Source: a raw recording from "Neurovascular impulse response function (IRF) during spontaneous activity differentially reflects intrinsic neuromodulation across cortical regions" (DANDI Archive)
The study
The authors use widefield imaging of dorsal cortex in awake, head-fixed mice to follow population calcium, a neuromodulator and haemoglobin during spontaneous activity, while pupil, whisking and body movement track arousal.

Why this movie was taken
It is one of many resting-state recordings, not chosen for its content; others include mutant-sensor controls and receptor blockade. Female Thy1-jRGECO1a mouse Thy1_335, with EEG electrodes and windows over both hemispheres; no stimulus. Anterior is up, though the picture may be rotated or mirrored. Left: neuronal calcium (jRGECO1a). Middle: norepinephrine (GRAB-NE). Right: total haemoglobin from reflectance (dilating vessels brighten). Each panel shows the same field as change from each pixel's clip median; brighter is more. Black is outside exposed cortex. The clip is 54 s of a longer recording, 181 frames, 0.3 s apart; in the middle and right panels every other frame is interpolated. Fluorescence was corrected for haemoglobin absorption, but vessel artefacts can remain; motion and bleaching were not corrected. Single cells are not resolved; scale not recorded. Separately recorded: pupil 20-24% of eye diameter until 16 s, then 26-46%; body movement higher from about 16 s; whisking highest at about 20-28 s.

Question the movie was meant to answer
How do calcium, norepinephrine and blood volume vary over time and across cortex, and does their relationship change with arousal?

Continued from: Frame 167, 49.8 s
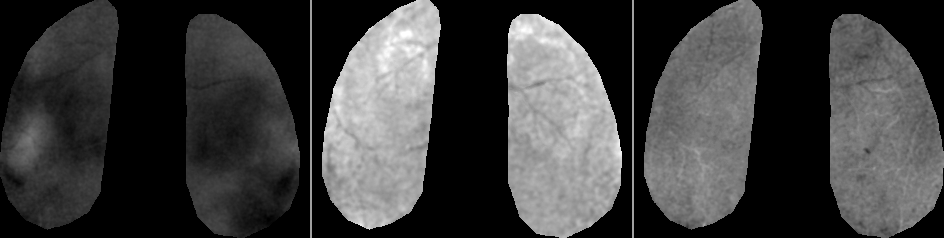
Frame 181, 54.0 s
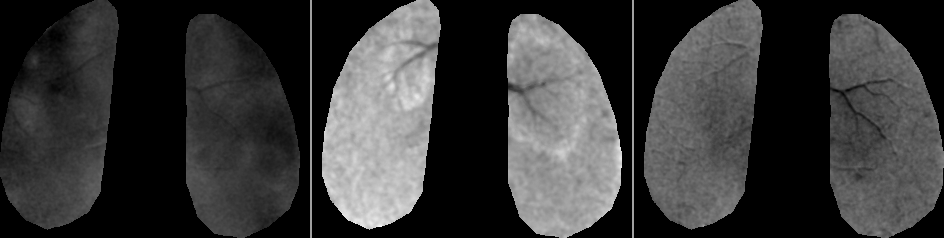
Pyramidal activity stays lateral while medial networks remain mostly quiet, and blood volume recovers without focal dilation, then falls again. Lateral foci shift between sites from 50.1 s, and at 51.0-51.6 s matching lateral sites fire over a deep bilateral lull. Posterior-medial calcium partly recovers at 51.9 s. Lateral foci reappear from 52.8 s, with the strongest in one hemisphere at 53.7 s, then fade to low, fairly even activity by 54.0 s. The matched sites suggest shared sensory-network drive. The recorded pupil has shrunk to 26% by now, and this lateral-only pattern resembles the quiet start.

The winding loops disappear by 50.4 s. Tissue haemoglobin rises diffusely from 51.6 to 52.8 s, fitting vessel rebound better than local coupling. Medial blood volume then drops by about 1.7 µM, back toward the deficit of the quiet state, as expected with lost medial drive and falling arousal.

GRAB-NE pulses up at 51.0 s with no change in haemoglobin, so absorption explains that pulse poorly and brief release or movement is possible. It then falls as blood volume recovers and rises again at 53.4 s as it drops, where absorption remains confounded. The straight trunks in one hemisphere darken sharply between 53.4 and 54.0 s in both GRAB-NE and haemoglobin; movement, venous compression or overcorrection explains this better than slow drainage.

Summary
Pyramidal networks fire in brief, often bilateral bursts, and blood volume follows locally after about a second, on top of broader vascular swings. Until 15 s, with the pupil small, lateral bursts (1.2, 11.4, 12.6 s) alternated with lulls and medial blood volume stayed 2-3 µM low. Bilateral bursting at 15.3-16.2 s accompanied the recorded arousal, and winding arteries dilated to a plateau at 18-19.8 s. During whisking, excitation swung between anterolateral (20.4-21.3, 24.9 s) and medial cortex (24.0 s); the first anterolateral volley was followed by the strongest anterolateral dilation of the clip at 22.2 s. Medial firing from 27.6 to 31.5 s kept medial blood volume high. Medial bursts at 35.1 and 46.2-47.4 s, both in periods of raised body movement, were followed by dilation at 36.0-36.6 and 47.4-48.0 s, then narrowing. By 54 s the pupil was small again, activity lateral and medial blood volume falling. Diffuse GRAB-NE rises (20.4-21.0, 38.4, 40.2-41.4, 46.2-46.8 s) mostly coincided with falls in blood volume. Norepinephrine could promote such constriction, but absorption and movement can mimic it.

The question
Partly. Calcium is regional and fast. Each region's calcium, relative to the rest of cortex, predicts its relative blood volume about 1.2 s later, with slow drift removed: mean r about 0.75 after 15 s and 0.45 before, so the lag is similar and the coupling is clearer with arousal. Arousal also raises left-right calcium correlation in every region (0.36-0.68 to 0.67-0.98). Medial calcium follows body movement (r = 0.90 in 2 s bins) and medial blood volume follows the pupil (r = 0.94). GRAB-NE is diffuse, does not follow the pupil closely, reaches its lowest level during whisking (22.8 s) and is highest late. Its steps oppose those of haemoglobin at zero lag (r = -0.41), without a consistent lead. A norepinephrine-insensitive sensor in another mouse fluctuated almost as much on this time scale (SD 0.5%, against 0.55-0.6% here), but without that opposition, so these swings cannot be taken as release one by one. In other work much of the response of GRAB sensors was reproduced by GFP (PMC12119086). Arousal, movement and medial activity rise together, and there is one main episode with a second at 46-50 s, so their effects are not separable here.

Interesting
1. Strong or sustained bursts dilate their own territory, lateral as well as medial (anterolateral at 22.2 s), while weak or brief lateral bursts (12.6, 39.9, 42.9 s) do not visibly. Burst size and duration, not region, probably set the response. Fairly sure. Test: optogenetic activation graded in duration in both areas, at rest and during movement.

2. Medial-posterolateral and anterolateral networks alternate in near-mirror form; the medial pattern follows body movement and the anterolateral one whisking. This could reflect movement-specific drive through thalamic or callosal paths, as fidgets drive much spontaneous brain activity and blood volume (PMC8802326). Fairly sure of the pattern. Test: regress many recordings on separate movements, then silence thalamus or callosum.

3. Blood volume sometimes collapses while calcium is high (19.8-21.0, 24.6-25.8 s), with GRAB-NE rising. Norepinephrine could briefly override neuronal dilation, or movement could create both signals. Low confidence. Test: the mutant sensor in matched movement bouts, faster imaging with motion correction, and adrenergic blockade.

